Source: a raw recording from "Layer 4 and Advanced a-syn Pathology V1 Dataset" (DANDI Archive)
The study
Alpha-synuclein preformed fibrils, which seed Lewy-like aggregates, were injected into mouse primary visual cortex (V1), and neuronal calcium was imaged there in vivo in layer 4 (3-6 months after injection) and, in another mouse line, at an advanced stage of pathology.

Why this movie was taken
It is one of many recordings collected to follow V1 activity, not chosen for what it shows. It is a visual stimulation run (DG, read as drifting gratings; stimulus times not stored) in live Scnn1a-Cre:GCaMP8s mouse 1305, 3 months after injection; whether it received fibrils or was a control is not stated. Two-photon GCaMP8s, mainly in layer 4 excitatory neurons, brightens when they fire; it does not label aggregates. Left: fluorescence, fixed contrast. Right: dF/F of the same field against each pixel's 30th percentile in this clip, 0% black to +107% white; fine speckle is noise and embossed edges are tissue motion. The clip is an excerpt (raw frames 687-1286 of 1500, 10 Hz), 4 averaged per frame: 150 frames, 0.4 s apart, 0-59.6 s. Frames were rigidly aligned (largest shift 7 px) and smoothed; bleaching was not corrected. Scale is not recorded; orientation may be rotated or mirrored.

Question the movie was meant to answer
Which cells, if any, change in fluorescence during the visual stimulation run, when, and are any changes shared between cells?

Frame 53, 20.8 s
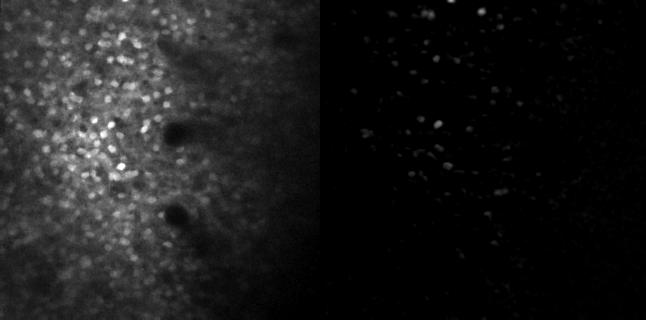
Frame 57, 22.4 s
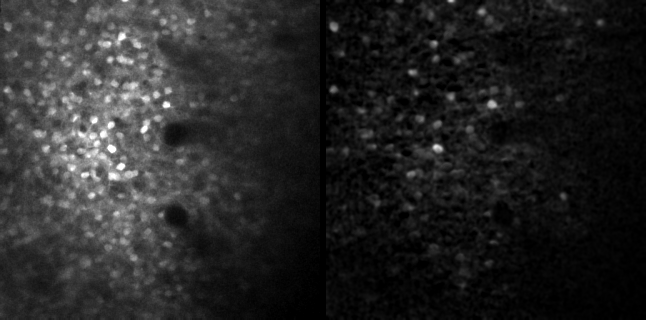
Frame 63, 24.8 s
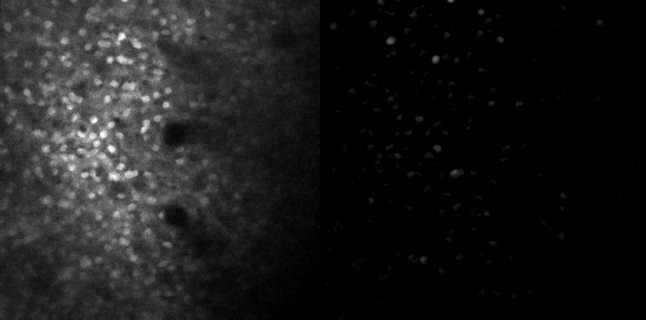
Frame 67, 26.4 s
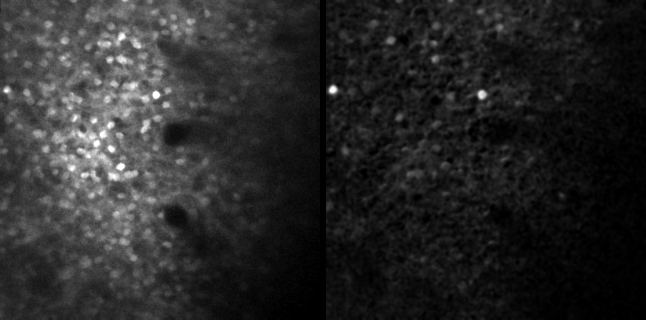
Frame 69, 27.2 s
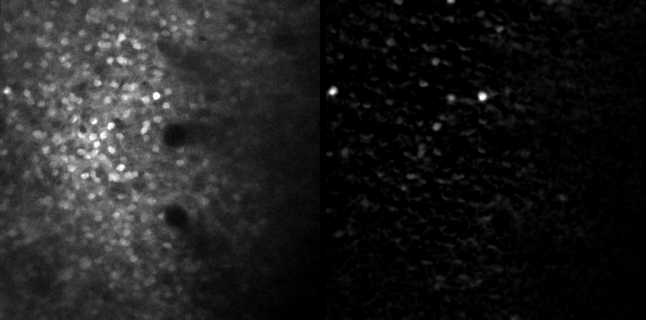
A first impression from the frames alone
Group onsets seem to fall at one phase of the ~4 s rhythm, about a second after the diffuse trough. Seen and in the notes: diffuse troughs near 20.8, 24.8, 28.8, 36.4-37.2, 40.8, about 45, 48.4, 52.8 and 56.8-57.2 s lie close to a 4 s grid. Many soma recruitments (18.0, 21.6-22.0, 26.0, 46.0, 50.0, 54.0 and 57.6 s) fall near one phase, roughly 1 s after a trough. The far-edge neuron's restarts near 26.0, 37.6 and 54.0 s fall near it too. Exceptions are the 28.8-29.2 s group, the 40.4 s trio and the trough at 15.2 s. The summary found no consistent timing for individual onsets; group onsets may carry what a mixture of tuned, untuned and spontaneous onsets hides. Inference: a paced stimulus first lowers or ends one diffuse response, then recruits tuned somata. Caveat: these times were picked by eye, and the returning diffuse signal can itself make soma onsets appear.

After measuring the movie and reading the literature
Cells switch on at two moments per cycle
In two recordings from one mouse, probably shown a visual stimulus repeating every 4 seconds, groups of visual cortex cells switched on at two moments about 2 seconds apart rather than one, and some cells kept to the same moment cycle after cycle; two recordings without the stimulus did not show this.

What cannot be tested comes first. Stimulus times and injection status are not stored, so the cause, the on/off identity of responses and any link to fibrils are inference.

The first reader proposed that groups of neurons switch on at one phase of a 4 s rhythm, about a second after a trough in diffuse signal. The rhythm is real: a 4 s component appears in 4 of 4 grating runs from three mice, weakly in one, and in 0 of 2 spontaneous runs. Its trough lies 2.0-2.4 s after run start, modulo 4 s, in 3 of 4; the fourth, 1389, is at 1.2-1.6 s. Four-frame averaging or a 60 s excerpt would not make a ten-frame period only in grating runs, so a paced stimulus is likely.

The single phase does not hold in this movie. The reader's 7 listed recruitments do share 2.45-2.85 s, but automatic detection finds two clusters, at 0.4-0.8 and 2.4-3.2 s. The two-per-cycle test is positive under four surround corrections, in both runs of this mouse (p = 0.001-0.039). A single phase is also weakly positive here if no correction is made (p = 0.04). The biggest group, 22 ROIs at 55.6 s, is at the missed phase. Mouse 1389 has one phase, and 1087 shows neither reliably. The reader was right that groups, not isolated onsets, carry the locking.

Cells also differ in preference. In this run 28 of 180 ROIs prefer the late phase in both odd and even cycles, 35 the early phase, and 10 switch, against about 11, 11 and 22 by chance; the other 1305 run gives 28, 31 and 7 of 199. Against this, without correction the early group is only 12 here, near chance alone, and over-correction could enlarge it. Yet both groups together exceed chance with no correction (p = 0.003 or less), and surround rings show none with early preference. The opposing pair is absent in 1389 (60 and 5) and 1087 (11 and 4). A few of many spontaneous tests were nominally positive (p = 0.028-0.047), but repeatable preference was absent in both.

The likeliest account is that two transitions of the stimulus recruit partly different cells, onset-like and offset-like. Two alternating stimuli could look the same. ON- and OFF-dominated V1 neurons and reliable grating-driven neuropil responses are known, so this is an ordinary visual property, seen in one mouse. Its use is practical: the cycle can be estimated from files lacking timing, and pooling phases can hide two groups.

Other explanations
1) Single-phase recruitment after one diffuse trough (first reader). Against in 1305: second harmonic significant in all four subtractions, both runs. For: positive without subtraction (p = 0.04), and 1389 does have one phase. As a full account of this movie 0.05.
2) Two different stimuli per cycle with no blank, or static then drifting, so groups reflect tuning. Not excluded; needs stimulus log. 0.35.
3) Diffuse contamination. For: onset counts follow the surround's rise in all 6 movies (r 0.49-0.67), and subtraction shrinks the late cluster. Against: rings show 0 early-preferring sites in both 1305 runs, yet both soma groups exceed chance with no subtraction. 0.07.
4) Over-subtraction making false early-phase cells. For: 12 cells become 35. Against: two-phase onsets and joint group excess exist at coefficient 0. Whole cause 0.05; partial contribution likely.
5) Motion, averaging, compression or excerpting. Blurred frames dropped; residual shifts at most 0.5 px. Four-frame averaging cannot create a ten-frame period; the same processing gave none in 2 spontaneous runs. 0.03.
6) Spontaneous slow rhythm: 0 of 2 runs at 4 s. 0.02.
7) Fibril effect: injection status unknown, untestable.

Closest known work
Nearest: PMC9072422 (opened; passages): mouse V1 neurons dominated by luminance onset or offset, clustered in ON/OFF domains. Same: two cell groups. Differs: luminance kernels, not grating cycles; no significant clustering here (Moran p = 0.12). Left as new: only this instance, in one mouse, with on/off identity unproven.
PMC5519560 (opened; passages): gratings drive coherent neuropil responses, more reliable than somata. Same: shared diffuse response. Differs: layer 2/3, 0.5-0.6 s gratings, no on/off split in passages read.
PMC7092962 (opened; passages): about 90% of layer 4 cells respond to gratings; offset not treated in passages read.
PMC6971207 (opened; passages): V1 calcium responses to phase-reversing gratings; different question.
PMC4537103 (opened; passages): late rebound after grating flashes reactivates the same cells, and cites a well-known OFF response; here groups tend to differ.
PMC11039481 (opened; passages): grating responses; offset cells not described in passages read.
PMC8643497 (opened; passages): striatal fibrils raise activity and synchrony in somatosensory layer 2/3; no gratings.
PMC11785254 (opened): search words found no grating or imaging passages.
PMC6948932 could not be opened.

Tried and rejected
Cell matching across the two 1305 grating runs: registration failed (correlation 0.11), so the 19-pair r of -0.16 (p = 0.74) is uninformative, and stability of preference between runs is untested. Repeated direction sequence: cycle-pattern correlation is high at lag 1 only and falls with lag in spontaneous runs too. Same stimulus order: zero-lag residual correlation 0.28 in the 1305 pair, but 0.58 at 18 s and 0.38 with a spontaneous run. My earlier use of odd/even r as evidence of two groups in every grating run: dropped, because surround rings also give high r with no opposing group; the group counts of a check replace it. A check was a syntax error, rerun as 28. Raw 10 Hz data and the rest of the 150 s run were unavailable; timing is limited to 0.4 s.

